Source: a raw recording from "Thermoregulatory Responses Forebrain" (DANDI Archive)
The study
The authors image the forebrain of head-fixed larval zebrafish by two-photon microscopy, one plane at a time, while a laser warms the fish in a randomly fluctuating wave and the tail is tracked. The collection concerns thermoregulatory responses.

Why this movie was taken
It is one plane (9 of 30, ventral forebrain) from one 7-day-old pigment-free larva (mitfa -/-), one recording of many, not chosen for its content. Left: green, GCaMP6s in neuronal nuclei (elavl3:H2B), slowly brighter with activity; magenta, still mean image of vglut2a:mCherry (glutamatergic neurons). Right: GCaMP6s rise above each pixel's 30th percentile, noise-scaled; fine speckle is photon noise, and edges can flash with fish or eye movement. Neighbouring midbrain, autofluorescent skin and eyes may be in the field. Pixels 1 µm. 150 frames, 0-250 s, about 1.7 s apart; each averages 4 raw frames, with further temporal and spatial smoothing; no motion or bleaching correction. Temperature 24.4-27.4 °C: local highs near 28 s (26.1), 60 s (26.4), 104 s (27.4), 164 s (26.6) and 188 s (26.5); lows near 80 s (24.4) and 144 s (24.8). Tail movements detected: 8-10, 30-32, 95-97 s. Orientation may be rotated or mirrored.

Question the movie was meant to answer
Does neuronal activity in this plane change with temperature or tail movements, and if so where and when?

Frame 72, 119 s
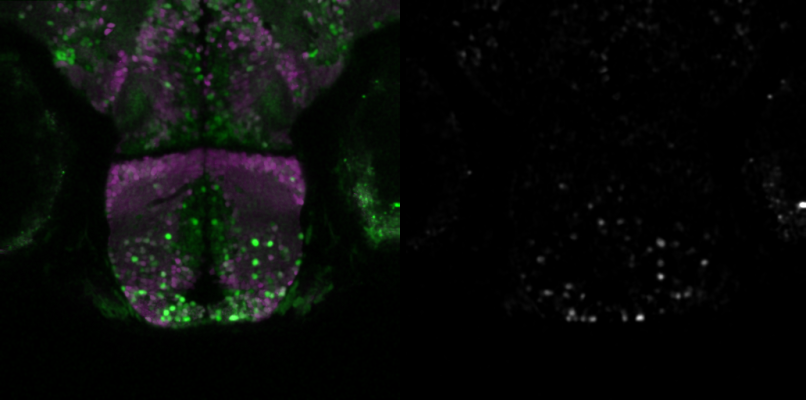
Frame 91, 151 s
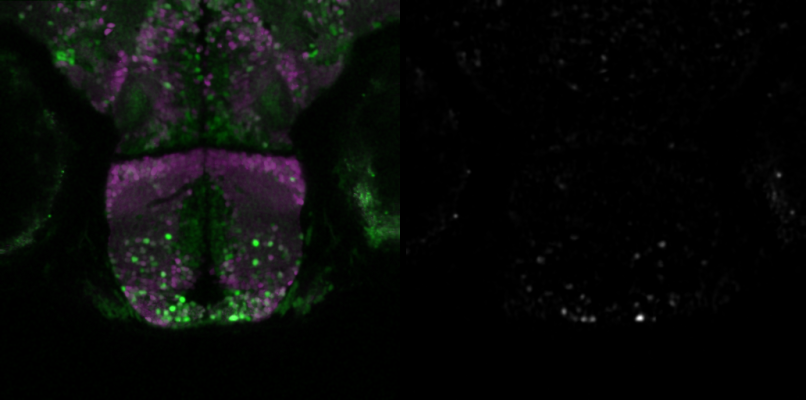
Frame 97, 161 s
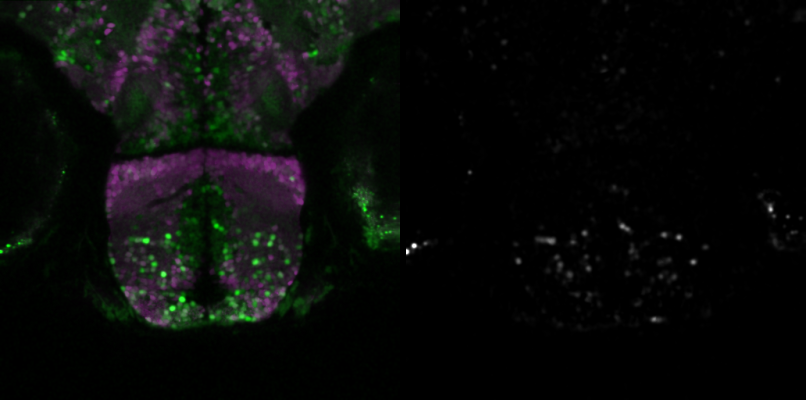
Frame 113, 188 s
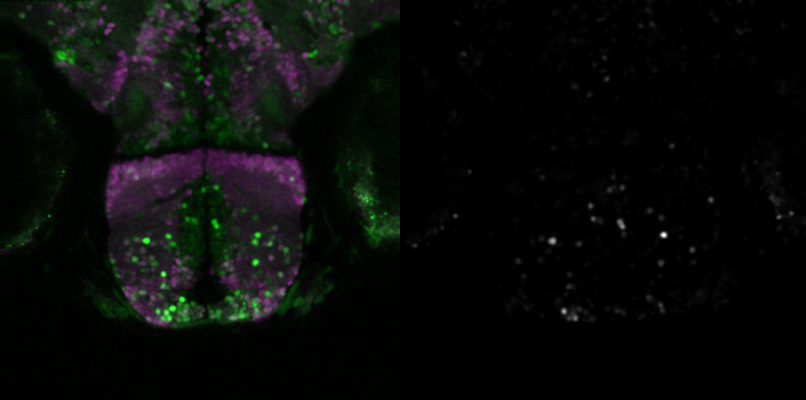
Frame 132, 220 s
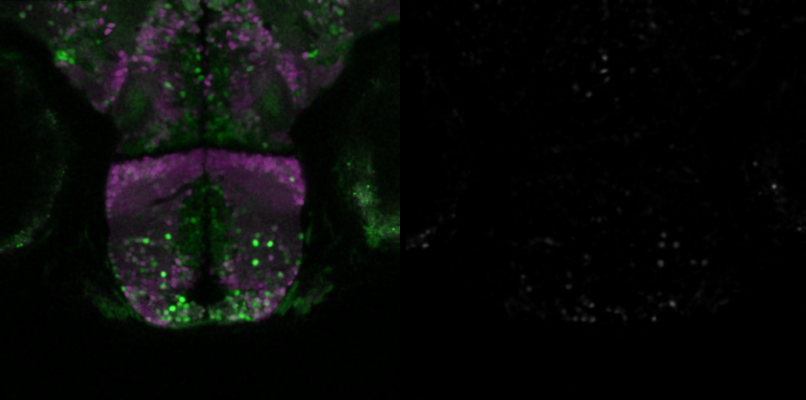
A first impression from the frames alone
A nucleus at the edge of the 'silent' glutamatergic band may be cool-active, with a warm-phase neighbour. A spot at closely matching positions is visible at 114-121, 143-149, 178, 200 and 235 s, near the lows at 116, 144, 176, 200 and 237 s. I cannot see it at 163-171 or 188-191 s, near warm highs. A second spot closer to the midline shows at 45-49 s and again at 171 s, near or just after the 48 and 164 s highs. The notes treat the band as unresponsive, so this may be a sparse thermal response there. It is weak except at 143 s and I do not see it at the deepest low (80 s). Several of its appearances fall when the eye outlines look like faint arcs, so a depth shift could expose it. Calling it glutamatergic is inference from its position.

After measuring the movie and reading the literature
A forebrain cell active during most coolings
One nerve cell in the ventral forebrain of a young zebrafish lit up near 8 of 10 dips in a fluctuating temperature, more like a signal of getting cooler than of being cold; the study that made the recording already describes a group of such cells.

No depth measurement, adjacent plane or repeated temperature wave was available, so a depth contribution is bounded here, not excluded.

One nucleus in this ventral forebrain plane, between the glutamatergic band and the fissure, brightens near 8 of 10 local temperature minima, on average one second away. Rotating the peak times never did better than 3.85 s. Seven of the eight rises exceed 60 %, up to 253 %, always at the same spot; one is weak, and minima at 18 and 52 s are missed. The first reader thought the deepest low was silent; the trace shows a peak there.

The cell reports cooling better than cold. In three of three held-out thirds, cooling rate predicted it better (r 0.71-0.83) than absolute temperature (0.38-0.47). Coldness relative to the recent average comes close (0.62-0.72), so those two are not sharply separated. The natural reading is a neuron driven while temperature falls, with a slow nuclear calcium signal that tops out as the fall ends. That the drive is sensory is inference.

The main evidence against this is in the eyes. Their outlines flash at the three largest events, and peak size follows flash size (r 0.73). Yet the cell also rises at 80, 176 and 233 s with little flash, and stays silent at a strong flash on warm temperature at 62 s and during the shift at the 97 s tail bout. Static nuclei change by a median of 7 % or less, and the temperature relation survives regression at -0.55. Movement may scale the response but is unlikely to create it. Frame averaging and smoothing could not align the events either.

The proposed warm-phase neighbour lies about 17 µm away. None of its five peaks falls on rising temperature, but no thermal model describes it beyond chance, so its tuning is open. The cool nucleus cannot be called glutamatergic from the still mCherry image.

In three other fish, 11 nuclei in similar boxes fitted cooling rate, against almost none expected. Only five of the 11 survive the same strict artefact regression, one or two per fish. The repeat is therefore partial. Such cells are at least as common elsewhere in the telencephalon, so the border is not special.

The recordings belong to the MINE study (PMC10310322, opened), which names dandiset 000235 and reports a forebrain-enriched cluster most responsive to slow cooling, with cold-level cells mainly in mid- and hindbrain. This nucleus is one clear example that fits that published class. What remains new is its position alone.

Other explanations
1. Heating-linked depth shift exposing a nucleus: about 7 % as sole cause; no direct depth test was possible. For: flashes at 114, 144 and 195 s match A's three largest peaks; static difference maps at those events correlate 0.22-0.40; W rises 34 % at 116 s and spot E 7-22 % at several events. Against: A rises at 80, 176 and 233 s with little flash; static nuclei change by a median of 7 % or less (5-95 %: -18 to +22 %); eye arcs do not follow temperature (r -0.09); W changes by 11 % or less at 6 of the 7 events where A rises above 60 %. Scan stabilisation was used. It may scale amplitude.
2. Eye-movement or arousal cell coinciding with cooling: about 5 %. Against: relation is -0.64 after eye regression; eyeR flashes at 62 and 6.7 s give no rise.
3. Absolute-cold cell: about 3 %. Peaks of 0.27 at both 25.9 °C (116 s) and 25.4 °C (198 s).
4. Thermal quenching of GCaMP: negligible; surround changes by 10 % or less.
5. Display processing: traces come from the left panel, not the baseline-subtracted right panel. Four-frame averaging and 1-2-1 smoothing are symmetric and cannot create 8 aligned events; no duplicated frames, no saturation. The 250 s excerpt limits the number of events, and A was picked because it looked cool-active; it ranks 4th of 415 nuclei.
Glutamatergic identity undecided: mCherry DoG 15.9 on the flank of a brighter spot; bright GCaMP nuclei elsewhere score 10-18.

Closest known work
PMC10310322 (opened, read in passages): the source of these data; same indicator and stimulus; reports a forebrain-enriched cooling cluster (cluster 4). What is left: only this one cell's position at the band-neuropil border, not shown to be special. It cites Haesemeyer 2018 (rate of temperature change) and 2019 (integration of fluctuations); neither was opened. PMC13121368 came up in searches, was not opened and was not used.

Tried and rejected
Sole causes: xy shift, eye flash, whole-field static change. Absolute-cold model for A. Any thermal model for W. Nucleus A2 (149,181), about 8 µm from A, is strong only at 144 s; its r=0.82 with A may be partly optical spill. Glutamatergic label from still mCherry: not decidable. First script failed on a missing module. Single-split validation was unstable and was replaced by three-fold; both are reported.

